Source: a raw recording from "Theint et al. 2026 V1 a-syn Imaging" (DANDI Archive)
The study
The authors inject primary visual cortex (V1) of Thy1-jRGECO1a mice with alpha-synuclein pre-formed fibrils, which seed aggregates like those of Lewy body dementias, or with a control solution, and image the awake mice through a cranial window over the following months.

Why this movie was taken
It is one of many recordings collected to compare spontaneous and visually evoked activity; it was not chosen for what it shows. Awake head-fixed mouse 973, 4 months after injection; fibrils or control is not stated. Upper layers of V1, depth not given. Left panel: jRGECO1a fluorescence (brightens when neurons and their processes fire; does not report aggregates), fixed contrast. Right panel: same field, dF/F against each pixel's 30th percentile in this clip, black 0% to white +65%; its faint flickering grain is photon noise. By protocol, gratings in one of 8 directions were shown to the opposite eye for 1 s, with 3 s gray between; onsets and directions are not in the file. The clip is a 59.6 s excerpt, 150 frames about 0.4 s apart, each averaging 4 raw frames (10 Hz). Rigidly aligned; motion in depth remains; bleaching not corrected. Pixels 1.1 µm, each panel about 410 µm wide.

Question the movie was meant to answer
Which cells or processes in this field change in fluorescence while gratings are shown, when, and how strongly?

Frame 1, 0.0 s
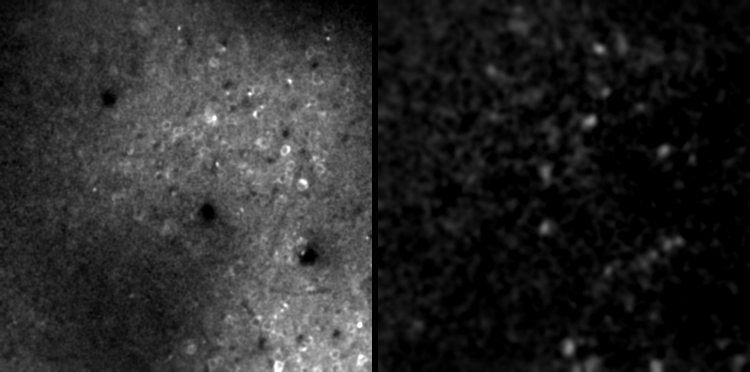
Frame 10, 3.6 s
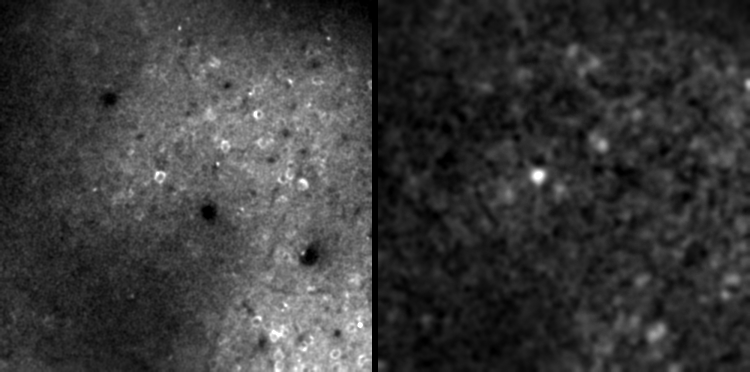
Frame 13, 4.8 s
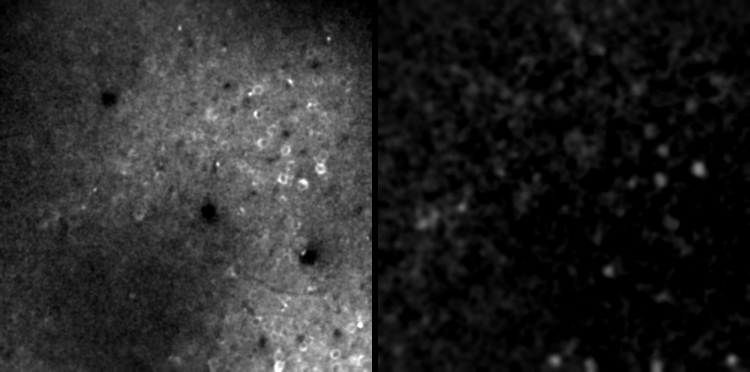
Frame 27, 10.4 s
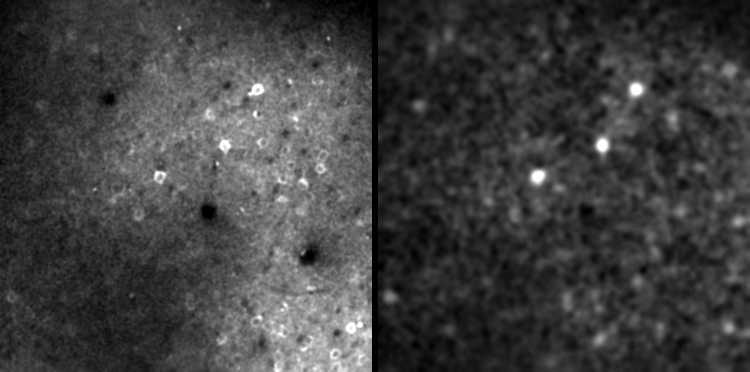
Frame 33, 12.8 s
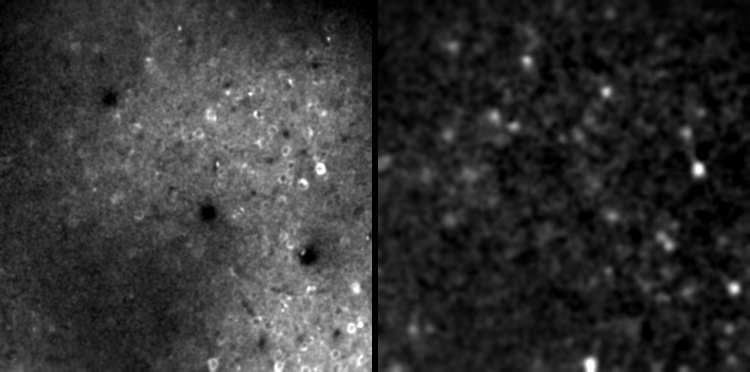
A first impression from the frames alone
The same neurons come back together every eight trials (32 s), as if the grating directions repeat in a fixed order. Seen: the sets at 12.8 and 44.4 s, 16.4 and 48.4 s, 24.4 and 56.4 s share cells. So do 8.4 and 40.4 s (lower-edge neuron, upper-middle soma, right-half soma), and more weakly 0.8 and 32.8 s, 4.4 and 36.4 s, 20.4 and 52.4 s. Background: eight directions, one grating per 4 s. Inference: the order is fixed and each set is the tuned population for one direction, so tuning could be recovered from a file that has no stimulus log.

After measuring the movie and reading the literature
Same neurons return every eight gratings, fixed order
In a mouse watching moving stripe patterns, largely the same groups of visual-cortex neurons lit up again eight presentations (32 s) later in all seven pairs that could be compared, which implies, although the stimulus log is missing, that the eight patterns were shown in one fixed repeating order.

What could not be tested comes first: there is no stimulus log, and each clip holds less than two full cycles, so each set returns at most once.

Neurons in primary visual cortex prefer gratings of particular angle or direction; a repeated grating should therefore recall much the same cells. The first reader saw sets of cells return after 32 s, eight trials of 4 s, and proposed a fixed order.

The pixels agree. Frames 32 s apart share cells. Among 348 spots, all seven trial pairs eight trials apart are alike (mean correlation 0.43; shuffled -0.07), and 12 of 14 best matches are eight trials away. Individually only 53 spots repeat clearly. Of seven named or visible cells followed, five recur (0.73 to 0.89); the upper-middle and right-half somata do not do so convincingly. Frames are not copied, and averaging, alignment and contrast treat all frames alike.

How general is it? Robust in three of five grating recordings, from two of four mice. In mice 408 and 284 it appears only after removing slow drift; uncorrected, they are not significant. It is absent from the one black-screen clip, an imperfect control because field and month differ.

The similarities also hint at the order. Of 2,520 circular arrangements, the one placing circle neighbours three trials apart fits best in three of five recordings, second in 284 and eighth in 408. Without detrending it slips to third in 432, 28th in 284 and 148th in 408. A constant jump between gratings is the likely reading for mice 973 and 432 and only suggested for the others. It would explain why sets 12, 20 and 44 s apart are also alike, 44 s nearly as much as 32 s. Actual angles, rotation sense and starting point remain unknown.

Strongly driven spots seldom prefer the opposite position on this circle to the orthogonal one (19 of 57), but with a looser threshold there is no difference (84 of 175). If the steps are 45 degrees that is unlike published superficial mouse V1; if they are 22.5 degrees it is ordinary. The log would decide.

The record gives no order and the paper could not be opened. The nearest opened study showed gratings in a declared fixed order; others randomise. What remains as new is small: the period, and probably the step rule, recovered from activity alone. It is useful for sorting tuning groups without a log, and it warns that direction and preceding grating are confounded. It says nothing about alpha-synuclein. Seen: recurrence. Inferred: fixed order and tuning as its cause.

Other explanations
1. Random or block-random order with chance matches: test, trial shuffling. 7 of 7 pairs match in main and 7 of 7 in both the 973 second field and 432. Under 1% there; not firmly excluded by 408 or 284 alone.

2. Copied or spliced frames: test, pixel-noise correlation at lag 80; about zero. Excluded.

3. Projection, averaging, excerpting or processing: 4-frame averaging, alignment, a fixed per-pixel baseline and one fixed contrast act the same on every frame and cannot select a 32 s partner; the same pipeline gives nothing in the spontaneous clip. Drift removal (a 16 s window) does lower lags 1-2 and helps 408 and 284, but the effect stands without it in 3 recordings. Excerpting limits us to one repeat.

4. Spontaneous ensembles, arousal or running rhythm: no 32 s peak in the black-screen clip (other field, one month later, dimmer: weak control). About 1-2%.

5. Response to any grating: predicts all 4-s multiples, but lags 4, 7, 9, 10 are -0.22 to -0.28. Not sufficient.

6. Longer sequence that happens to repeat here: about 3%; clips cover raw frames 242-1258.

7. Learned anticipation adding to it: untestable without log or omissions, and not needed.

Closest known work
Nearest: PMC8397766 (opened, keyword passages): mouse V1, 12 grating directions 'presented in order', 2 s on, 4 s gray, 8 repeats, stable grating responses. Same: fixed-order gratings and recurring tuned populations. Differs: order declared and monotonic. Left as new here: the period, and probably the three-step rule, read from activity in this dataset without a log.

PMC6448874 (opened): 8 gratings, two-photon at 10 Hz, random order in each repetition; the alternative design.

PMC6181368 (opened): Thy1-jRGECO1a tuned V1 responses to 8 directions; no sequence analysis in passages read.

PMC7092962 (opened): superficial mouse V1 direction index 0.32, i.e. a substantial opposite-direction response.

PMC10849505 (opened): repeated fast ABCD grating sequences change V1 responses; sequence known.

PMC10959658 (abstract only): topological structure of V1 responses to stimulus rotation; related to the ring.

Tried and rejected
Phase from the fraction of very active spots chose poor phases; 284 gave p=0.08, 1 of 14 matches. Replaced by a phase from similarity at other lags, then checked over all 10 phases: detrended, p<0.005 at 7, 4, 4, 6 and 2 phases in main, 973 second field, 408, 432 and 284, and 0 in the spontaneous clip; without detrending 3, 3, 0, 2, 0 and 0.

Common starting point across mice: zero shift ranks 32-33 of 4,096; a constant-step order is nearly shift-invariant, so this is not used.

Right dF/F panel, pixelwise: large common offset; in main 44 s (0.709) exceeds 32 s (0.698), and in 408 and 284 32 s is not the top lag (408: 0.664, below 8, 12 and others). Weak or contrary.

180-degree orientation model on the same ring: R2 about 0-0.05 or negative sign.

Held-out preferred position repeats in only 12 of 46 (973 second field) and 3 of 8 (284) spots.

First named-cell traces were misplaced and replaced by a check.

